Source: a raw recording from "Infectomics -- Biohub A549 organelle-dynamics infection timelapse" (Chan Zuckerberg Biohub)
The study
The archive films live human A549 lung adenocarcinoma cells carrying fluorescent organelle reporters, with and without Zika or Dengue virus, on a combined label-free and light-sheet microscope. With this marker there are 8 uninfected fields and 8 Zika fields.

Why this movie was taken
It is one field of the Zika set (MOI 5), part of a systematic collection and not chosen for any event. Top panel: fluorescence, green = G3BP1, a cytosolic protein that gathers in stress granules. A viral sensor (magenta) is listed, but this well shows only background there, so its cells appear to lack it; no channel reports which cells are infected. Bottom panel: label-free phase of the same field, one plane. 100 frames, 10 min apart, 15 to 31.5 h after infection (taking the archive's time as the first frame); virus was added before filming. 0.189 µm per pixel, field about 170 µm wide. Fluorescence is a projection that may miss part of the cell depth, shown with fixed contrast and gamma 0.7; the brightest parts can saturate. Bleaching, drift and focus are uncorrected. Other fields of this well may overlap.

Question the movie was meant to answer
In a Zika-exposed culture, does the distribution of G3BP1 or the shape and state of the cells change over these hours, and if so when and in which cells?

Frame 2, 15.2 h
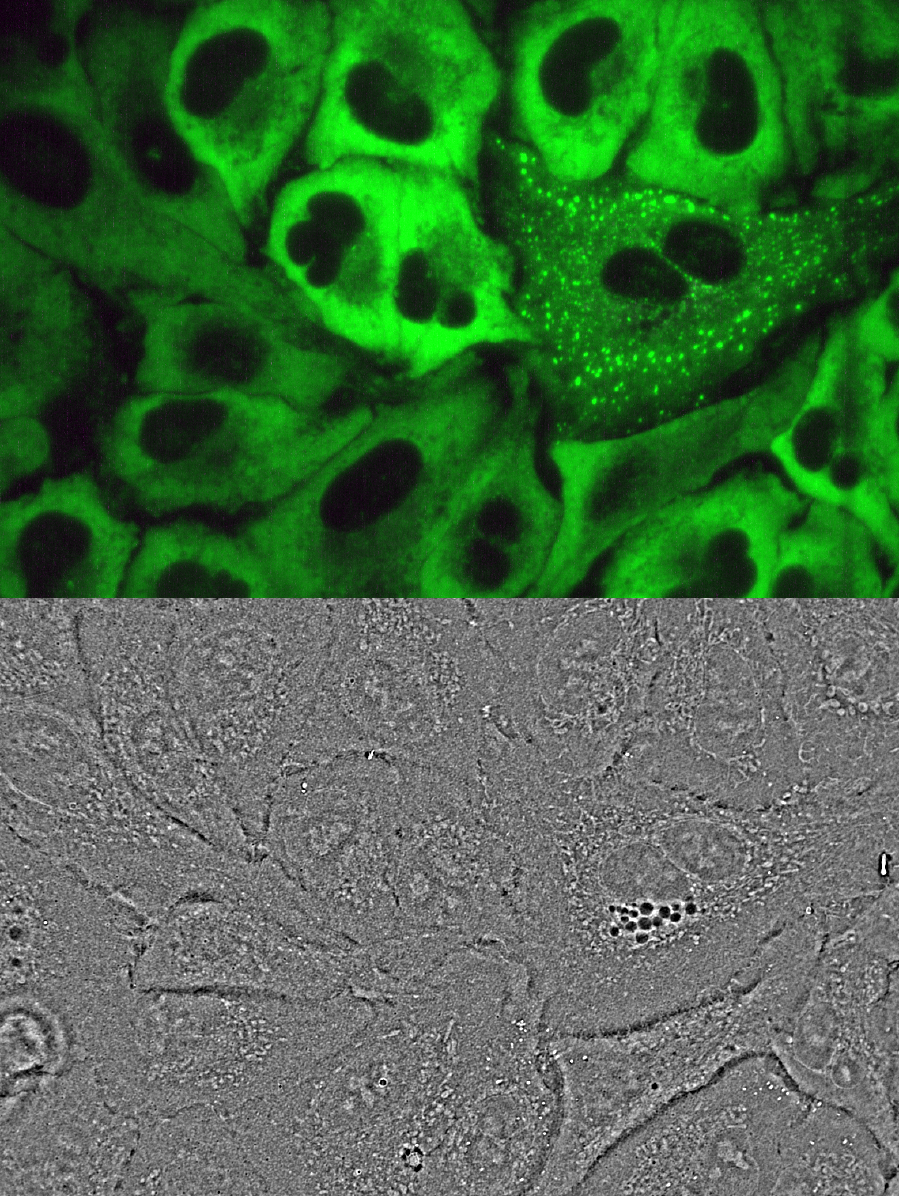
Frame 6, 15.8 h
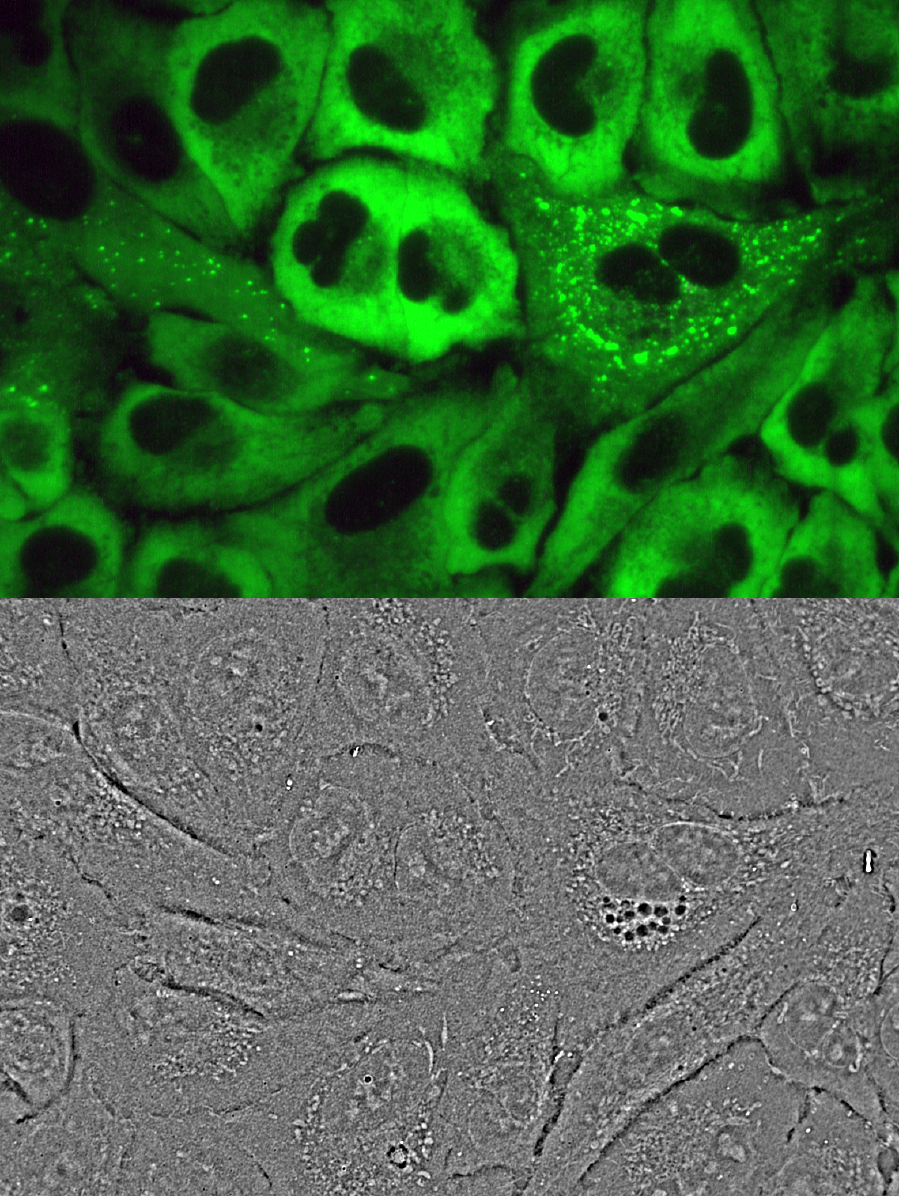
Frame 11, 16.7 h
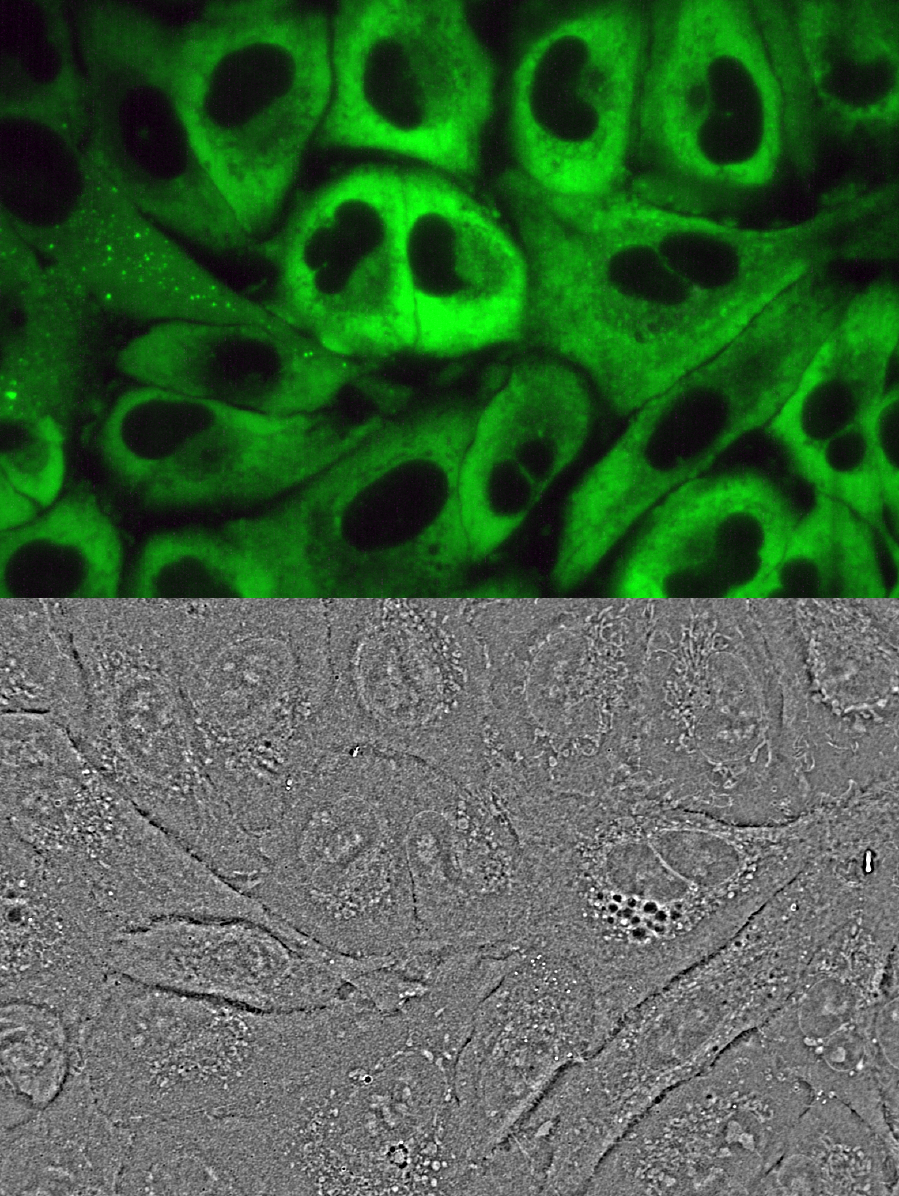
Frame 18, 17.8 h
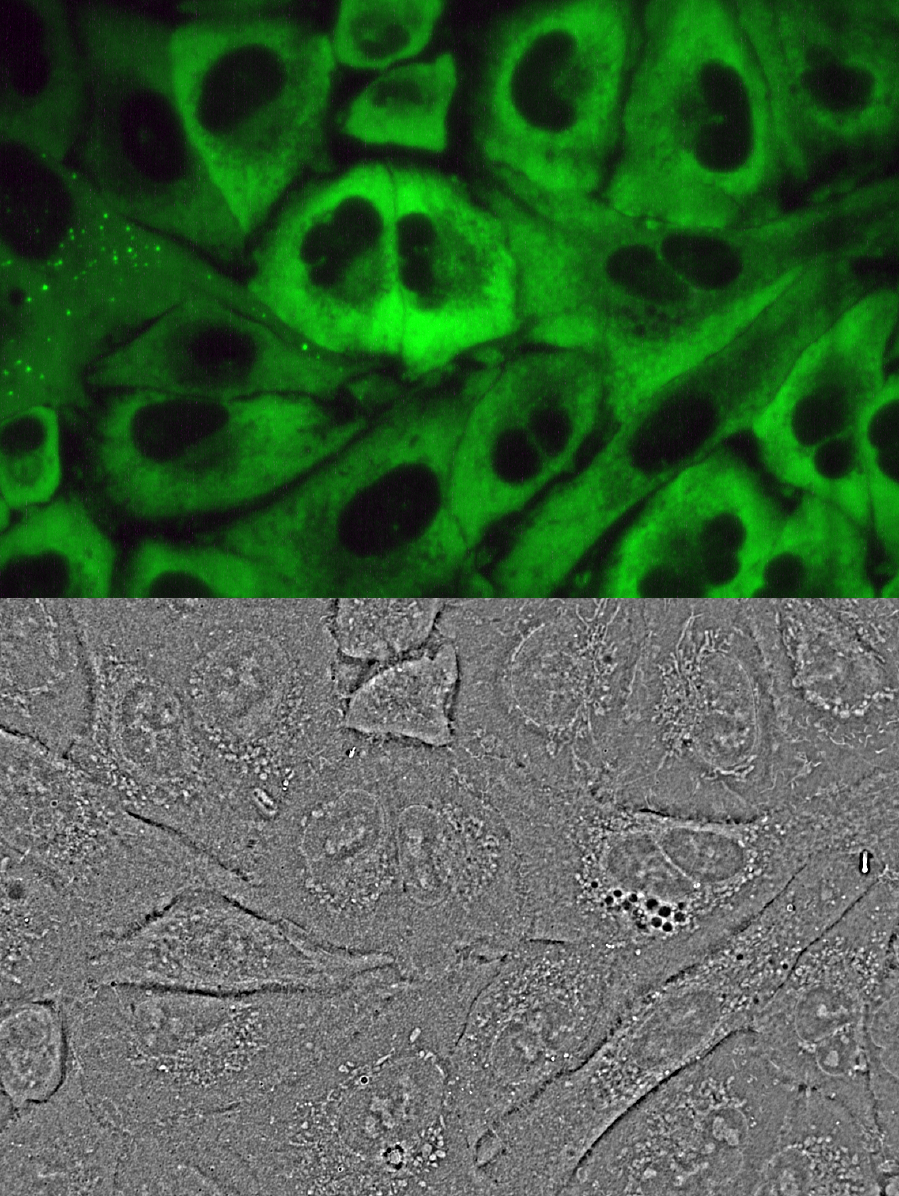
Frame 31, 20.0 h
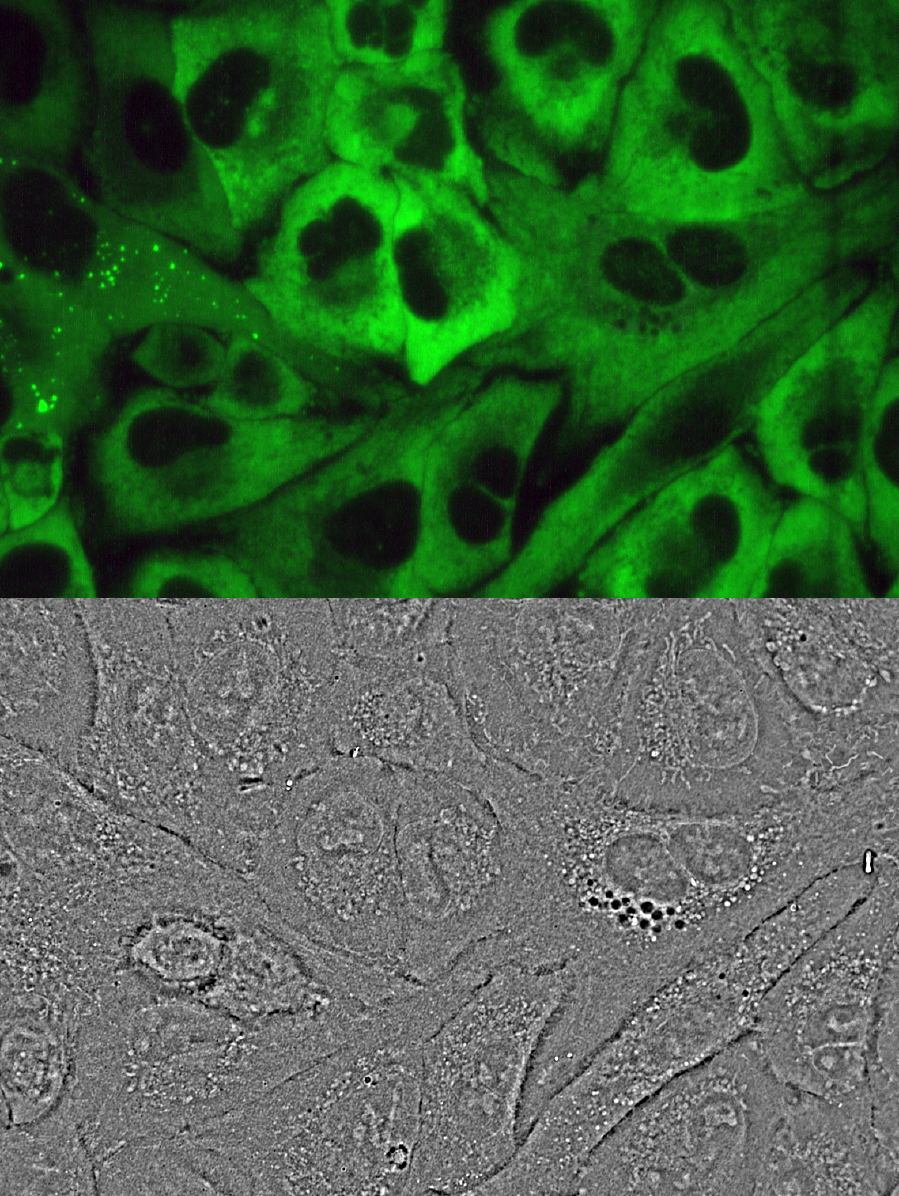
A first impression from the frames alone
One cell runs two different stress-granule episodes about seven hours apart and dies in the second. Frames: in the first episode the cell is packed with hundreds of condensates that coarsen, and the pool between them is dim; it clears by about 17 h. In the second, from frame 54, sparser puncta sit in a still visible dispersed pool, stay scattered for nearly three hours without obvious coarsening or gathering, and never clear before collapse. Known: eIF2α phosphorylation and GADD34 feedback can cycle granules in hepatitis C infection. Inference: the second stall is more than a repeat of the first. It may release less mRNA, involve G3BP1 partly held by viral RNA or protein, or form stiffer condensates.

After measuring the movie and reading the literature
Two unequal granule episodes before one cell's death
In a Zika-exposed culture, one cell dissolved a heavy load of G3BP1 granules, looked clear for about seven hours, then suddenly formed a sparser set that lasted about three hours until the cell collapsed; why is unknown.

What cannot be tested comes first: nothing in these movies reports infection of this cell, translation, eIF2alpha, RNase L or granule composition. The sequence is seen; its cause is not.

In 1 cell, two granule episodes precede collapse. At the first focused frame (15.2 h) the cytoplasm is crowded with G3BP1 granules. The cell contracts, the granules shrink and vanish by 16.7 h, and the dispersed pool brightens. Granules return within one 10-min step at 23.8 h, persist to 26.7 h, and at the next frame the cell has rounded and blebbed. An overlapping field shows the same cell with the same timing, so focus did not create the episodes.

The amounts differ: granule excess is at least 17% of the signal first and 7% early in the second, against 2.5% between. Density is roughly 0.14 against 0.10 per µm². A projection that may miss depth, hand outlines, saturation, bleaching and contraction could each alter this difference. Median granule size hardly separates the episodes.

The first reader's 'no coarsening' is not upheld: granule size and condensed share rise until death (7.5 to 10.7%), and mean distance to the nuclei falls. In the overlapping field, however, counts fall from 41 to about 24-28 rather than staying level; sizes were not measured there. The first episode's loss of count mostly follows cell contraction.

The exact heavy-sparse-death sequence appeared in 0 of 4 independent fields opened. One other cell, in 1 of 2 independent Zika fields, had two episodes, but its second was no weaker, which speaks against general damping. No granule-filled cell appeared in sampled frames of 2 uninfected fields. A neighbour carried granules almost throughout without dying.

Repeated entry into the integrated stress response is my best guess (about 45%): Zika in A549 drives PKR-dependent eIF2alpha phosphorylation peaking near 24 h. Feedback through GADD34 or CReP can weaken later granules but is not shown here. A non-viral start-of-film insult for the first episode (25%) and a switch to RNase L bodies (15%) remain open.

No paper accompanies the data. The nearest opened work images G3BP1 granules forming and dissolving in other virus infections, as averages; hepatitis C oscillation is recalled, unverified. What is left as new is one measured example, infection status unknown. Next: RNase L and PKR knockouts, PABP or poly(A) markers, and viral RNA staining of filmed cells.

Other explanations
1. Change of granule type, stress granules then RNase L-dependent bodies (about 15%). For: RNase L gives smaller, more spherical G3BP1 foci in A549 (PMC7008361); second puncta are sparser and scattered. Against: median size nearly overlaps between episodes, second set grows, wild-type A549 formed only RLBs after poly(I:C) there; no marker.
2. First episode from handling, start of filming or another insult, unrelated to virus (about 25%). For: present at the first focused frame, clears within about 100 min while the cell contracts. Against: other cells in the field are not packed, not seen in the 2 uninfected fields; the left neighbour starts by frame 4.
3. Bystander paracrine granules (about 8%): these clear within 20 min of removal (PMC8976915); clearance here is slower.
4. Stiffer condensates or G3BP1 held by viral RNA (first reader; about 5%): untestable here; growth argues weakly against.
5. Projection or focus as the source of the episodes (about 2%): excluded by the overlapping field's matching timing. As the source of the DIFFERENCE in amount (not excluded, perhaps 10-15%): the projection may miss depth, and cell height changes as it contracts.

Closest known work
Nearest opened: PMC13497286 (passages): live G3BP1 imaging every 10 min for about 22 h during coronavirus and alphavirus infection; granules form and dissolve, plotted as averages per cell. Same method and transient granules; differs in virus, and no recurrence within a cell in the passages read.
PMC10653888 (passages): Zika in A549, PKR-dependent p-eIF2alpha peaking at 24 h; no single-cell granule history in passages read.
PMC7008361 (passages): RNase L bodies against stress granules, live A549; poly(I:C), no recurrence in passages read.
PMC5520719 (passages): prior stress weakens later granule maintenance; drugs, neuronal cells.
PMC10830107 (passages): G3BP1-dependent condensation of Zika RNA; SGs in Zika-infected RNase L-knockout A549.
PMC8976915 (passages): bystander granules.
PMC6613768 (abstract only): Zika disrupts arsenite-induced granules.
Hepatitis C granule oscillation (Ruggieri 2012) is recalled only, a lead my searches did not return.
Left as new: a single Zika-exposed cell with two measured, unequal episodes; an example, not a new kind.

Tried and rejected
- Whole-field spot counts: dominated by texture and edges, high in uninfected fields too; cannot support absence in controls.
- field_B_2_001000 as a replicate: same cell.
- First-episode coarsening from falling counts: density nearly constant as the ROI shrinks.
- Second episode without coarsening: contradicted by a check.
- General damping of second episodes: contradicted by the other two-episode cell.
- Granules as a predictor of rapid death: contradicted by the left neighbour.
- Not run: repeat of size analysis in the overlapping field, full tracking of all cells, the remaining 3 movies, full-depth stack.

